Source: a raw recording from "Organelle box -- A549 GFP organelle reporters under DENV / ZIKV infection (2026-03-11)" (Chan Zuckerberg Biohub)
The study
Live A549 human lung adenocarcinoma cells, each well carrying one of six GFP-tagged organelle markers, were imaged in 3D every 6 h on a spinning-disk confocal. Conditions were two uninfected wells, Dengue virus and Zika virus.

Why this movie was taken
It is one uninfected control field (well A3) from a collection of 35 fields with this marker (17 uninfected, 9 Dengue, 9 Zika), made so that infected and uninfected wells can be compared. It was not chosen for any event and may be uneventful. Left panel: GFP-tagged PNPLA2, a lipid droplet marker, as a maximum projection that may not span the cells' whole depth; gamma 0.7, fixed contrast, and the brightest parts can saturate. Right panel: label-free phase of the same field, one plane, reconstructed from brightfield. No nuclear, membrane or infection channel is shown. There are only 4 frames, at 0, 6, 12 and 18 h after the first; cells can move, divide or detach unseen between them. Scale 0.353 µm per pixel. Bleaching, drift and focus are not corrected.

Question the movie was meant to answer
Without virus, how do the PNPLA2 signal and the cells' number, shape and position compare across the four time points, and what, if anything, changes?

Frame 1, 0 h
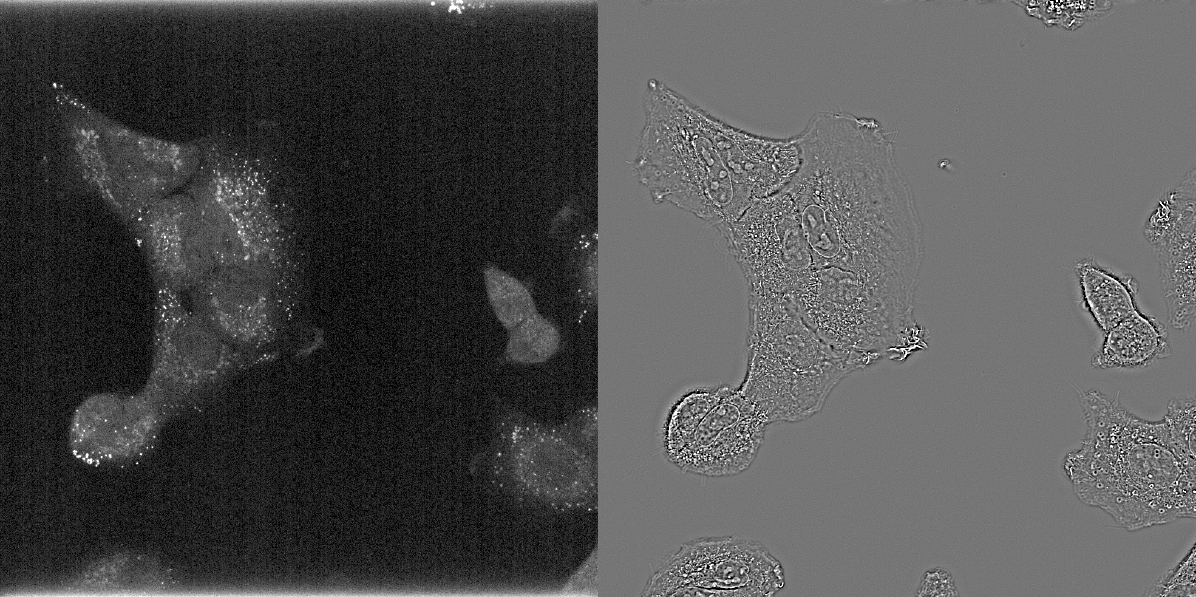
These uninfected A549 cells store and break down lipid without viral stress, the baseline against which Dengue and Zika wells will be compared. A549 cells keep surplus fatty acids as triglyceride in lipid droplets. PNPLA2, also called ATGL, is the lipase that docks on droplets and cuts the first fatty acid from each triglyceride, supplying fuel and membrane building blocks. In other work, ABHD5 activates it and G0S2 restrains it [PMC3198459], and Dengue virus drives autophagy that depletes droplet triglyceride [PMC3185800], so droplet number or placement could shift with infection.

Here PNPLA2 occupies two pools: a dim haze through the cells and bright puncta. The puncta tend to sit on optically dense granules in phase, as droplets should, though without a lipid dye some could be other vesicles. They scatter through a cohesive island of spread cells, about eight nuclei in all, with dark seams between several of the cells and a flat lamella along the outer side. The thicker, rounder end of the island has one clear nucleus and probably a second beside it, so it may be two overlapping cells; its brightest puncta gather along the free edge.

The cells differ strikingly: two small, compact cells, separated by a seam and lying apart from the island, hold haze with almost no bright puncta. They may be recent daughters with few droplets, but their division was not seen. Open substrate around the island leaves room to spread and migrate.

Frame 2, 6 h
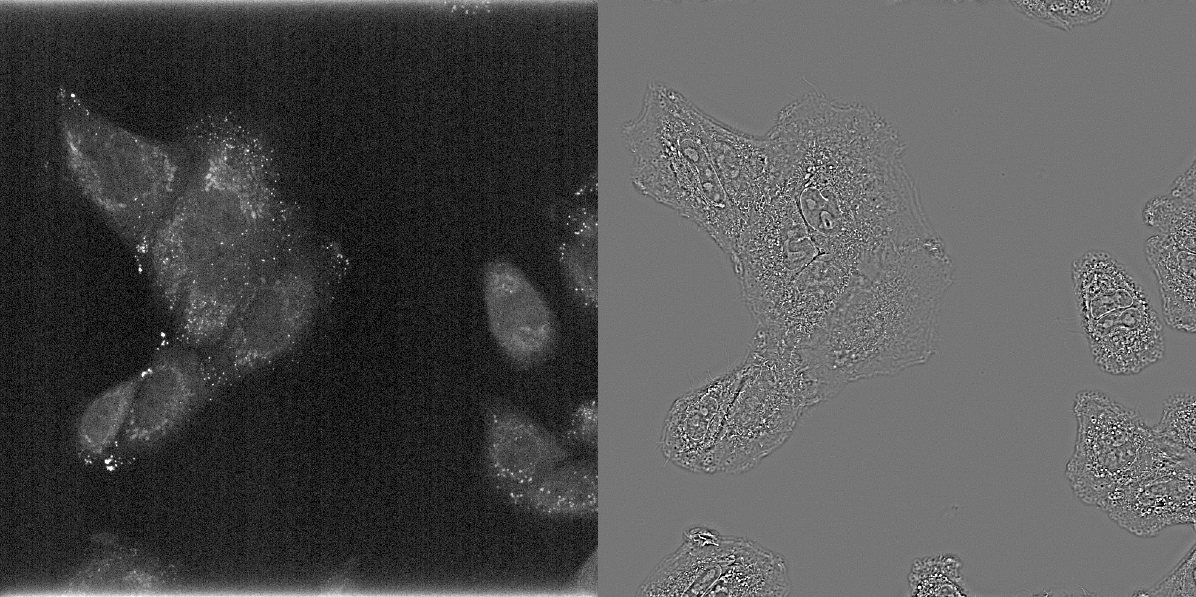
The uninfected cells are reshaping and staying attached, with no sign of rounding or death. The island covers about 12% more area, roughly 8,700 to 9,700 µm². The folded ruffle at its outer corner has given way to a flat, spread cell, which extends the lamella already present at 0 h and fits actin-driven spreading onto free substrate. At the island's lower end, two elongated cells now lie side by side with a clear seam. The island still holds about eight nuclei, so this needs no division: two overlapping cells may have flattened, or a neighbour may have slid down.

The compact pair has merged into one oval outline. Phase shows two nuclei facing each other inside it, and PNPLA2 haze gathers toward the two poles with no narrow seam between. Tightly apposed daughters or a newly shared cytoplasm could both look like this; fusion or a failed late division is untestable without a membrane marker.

In the island, clear PNPLA2 puncta are nearly as numerous as before, about 320 against 340, but the brightest have fallen by about a quarter. Droplets may have shrunk or PNPLA2 left them, though bleaching, overlap or a focus shift could do the same. Some of the brightest puncta remain clustered at the island's lower edge.

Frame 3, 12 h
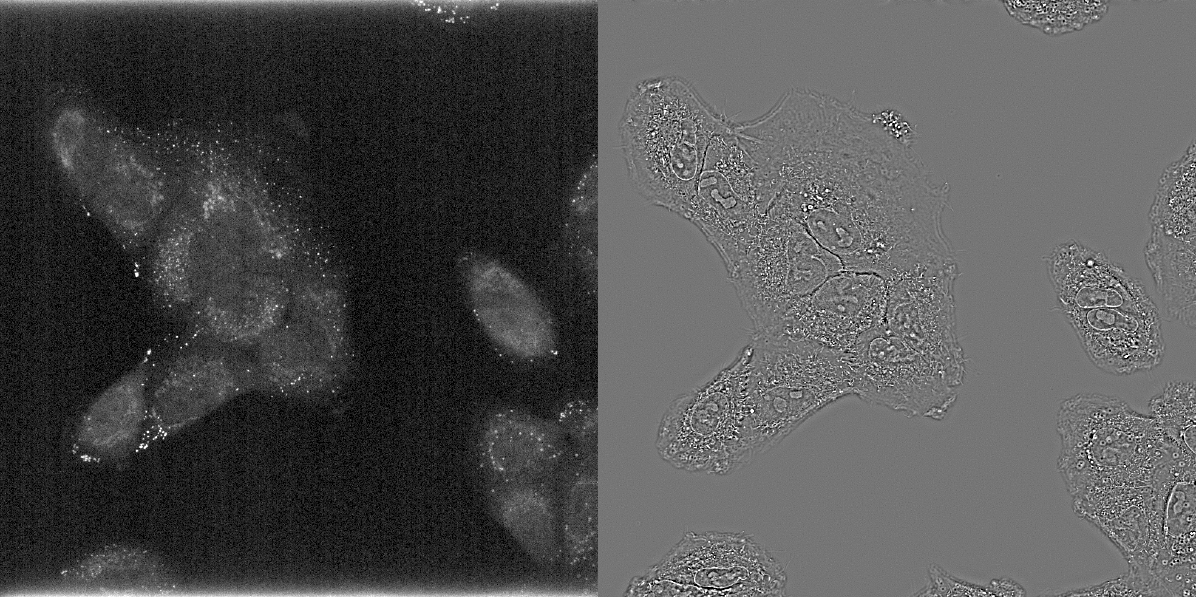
The uninfected island keeps spreading, to about 11,400 µm², and probably gains a cell by division. On its outer side, where one nucleus was visible at 6 h, phase now shows two nuclei touching each other in finely granular cytoplasm, as recent sisters would. No mitosis was caught, and the soft focus there at 6 h could have hidden a second nucleus.

The outer lamella has widened, and its edge toward the upper cells is now a smooth inward arc, which fits actomyosin tension between adhesions. Small PNPLA2 puncta are scattered through this sheet, probably carried outward as the cytoplasm flattens. The count of clear puncta in the island is almost unchanged, about 325, so a similar population is spread over more area. A granular body at its margin carries only faint PNPLA2 haze and could be a ruffle, debris or a cell fragment.

Dark seams between the three central cells are sharper than before, and PNPLA2 clusters sit beside each nucleus. The upper cells' two nuclei have moved apart, from about 11 to 20 µm, with a boundary between them.

In the former compact pair, two nuclei press together inside one oval without a narrow seam in the PNPLA2 haze. This makes a binucleate cell more plausible, whether by fusion or incomplete cytokinesis, though tightly apposed daughters still fit. Its first clearly bright puncta now sit along its edge.

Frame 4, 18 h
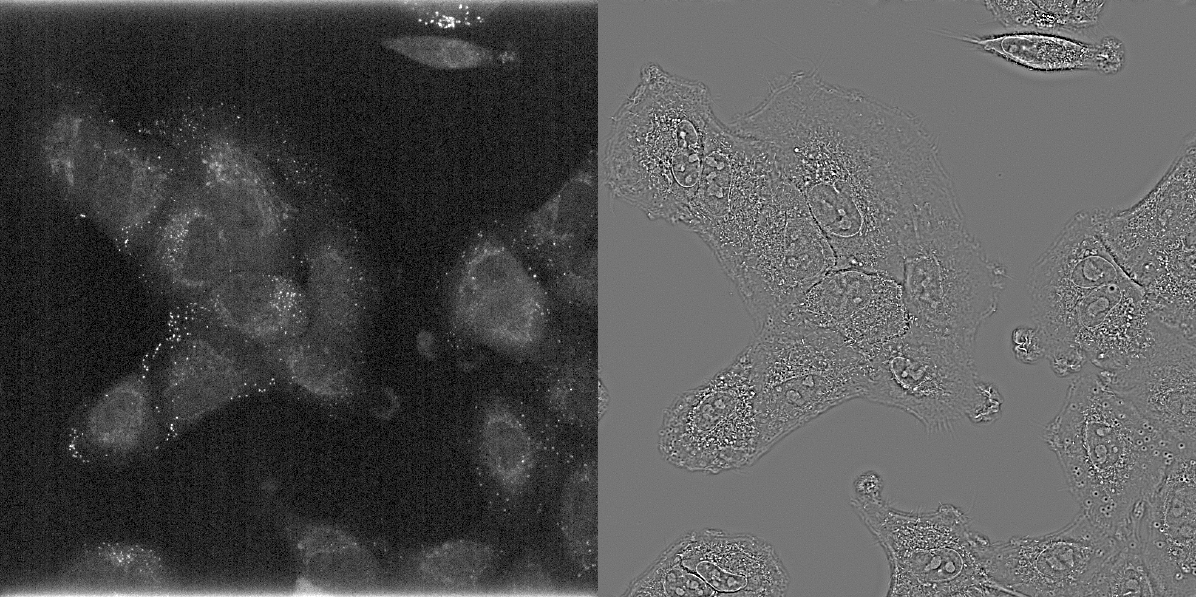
The uninfected cells are still spreading and migrating, and the field is more crowded: cells now cover about 57% of it, against 42% at 12 h. The former compact pair has flattened and joined neighbours along a dark seam. Its two nuclei have rounded and still lie together, with no visible seam in the PNPLA2 haze between them, strengthening the case for a binucleate cell. More small PNPLA2 puncta dot its periphery, so its droplet-poor look was probably a temporary state.

The two nuclei on the island's outer side have separated, and each now has its own mound of PNPLA2 haze, as expected if sister cells are spreading apart. The central cell beside them stays almost encircled by a border, with a tight PNPLA2 cluster inside it. The upper cells' nuclei have drifted back toward each other, to about 14 µm, so their separation was a shuffle within the sheet.

A spindle-shaped cell has probably migrated in, and cells that were only partly visible at the lower edge now extend well into view. Several processes end in granular knobs, and small bodies with faint PNPLA2 haze lie nearby, perhaps retracting tails or shed fragments; death cannot be excluded.

Across 18 h, PNPLA2 kept its haze-and-puncta pattern. The island grew by about half while its clear puncta stayed near 300 to 340, so they became sparser per area.

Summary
These uninfected A549 cells kept PNPLA2 in two pools while they spread, migrated and became more crowded. PNPLA2 (ATGL) is known to dock on lipid droplets and cut triglyceride, releasing fatty acids for fuel and membranes; tagged enzyme in hepatoma cells is also both cytoplasmic and on droplets [PMC7316345]. The puncta here tend to sit on optically dense granules, so they are probably droplet-bound enzyme, though no lipid dye confirms this.

At 0 h, puncta filled much of the main island, which already had a flat outer lamella, while a compact pair showed almost none. By 6 h, a ruffle at the island's outer corner had given way to a spread cell, the brightest puncta were fewer, and the pair had become one oval with two nuclei. At 12 h, the lamella had widened and carried scattered puncta, the island's outer side showed an extra nucleus, and the oval had its first bright edge puncta. By 18 h, the oval had flattened against neighbours, the two outer nuclei had separated, a spindle-shaped cell had appeared, and cells occupied more of the lower edge. The cells mostly stayed attached, and no mitosis was caught.

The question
The movie answers this partly. All four frames show PNPLA2 as haze plus puncta. In the island, clear puncta stayed near 300 to 340, while its area grew from about 8,700 to 13,200 µm², so their density fell by about 40%. The share of bright puncta across the field also fell, from about 30% to 18%. It fell in two of three other uninfected fields too, but barely in the third. Dilution by spreading explains falling density; bleaching, focus or lipid use could explain the dimming. Cell cover rose from about 32% to 57% of the field, by spreading, entry and probably one division between 6 and 12 h in the island. Border cells prevent a firm count. Two wells do not define the uninfected range.

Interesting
First, the compact pair at 0 h and the spindle-shaped cell at 18 h show haze with few bright puncta, and the pair gains puncta from 12 h as it spreads. Droplet-bound PNPLA2 may depend on cell shape or time since division. Confidence is low to moderate, because thicker cells could hide puncta. Imaging every 10 minutes with a lipid dye and full-depth stacks would test this.

Second, the pair starts with a seam between two cells, loses it by 6 h, and still has two adjoining nuclei at 18 h, suggesting a binucleate cell formed by failed cytokinesis or fusion. Confidence is moderate for shared cytoplasm and low for its origin. A membrane marker, photobleaching across the midline and faster imaging would distinguish these.

Third, the brightest puncta repeatedly gather at cell margins, especially at the island's lower end in every frame. They could be droplets held at the periphery, or lysosomes or other vesicles. The pattern is fairly certain, its identity uncertain. Co-staining lipid and LAMP1, then disrupting microtubules, would test identity and transport.

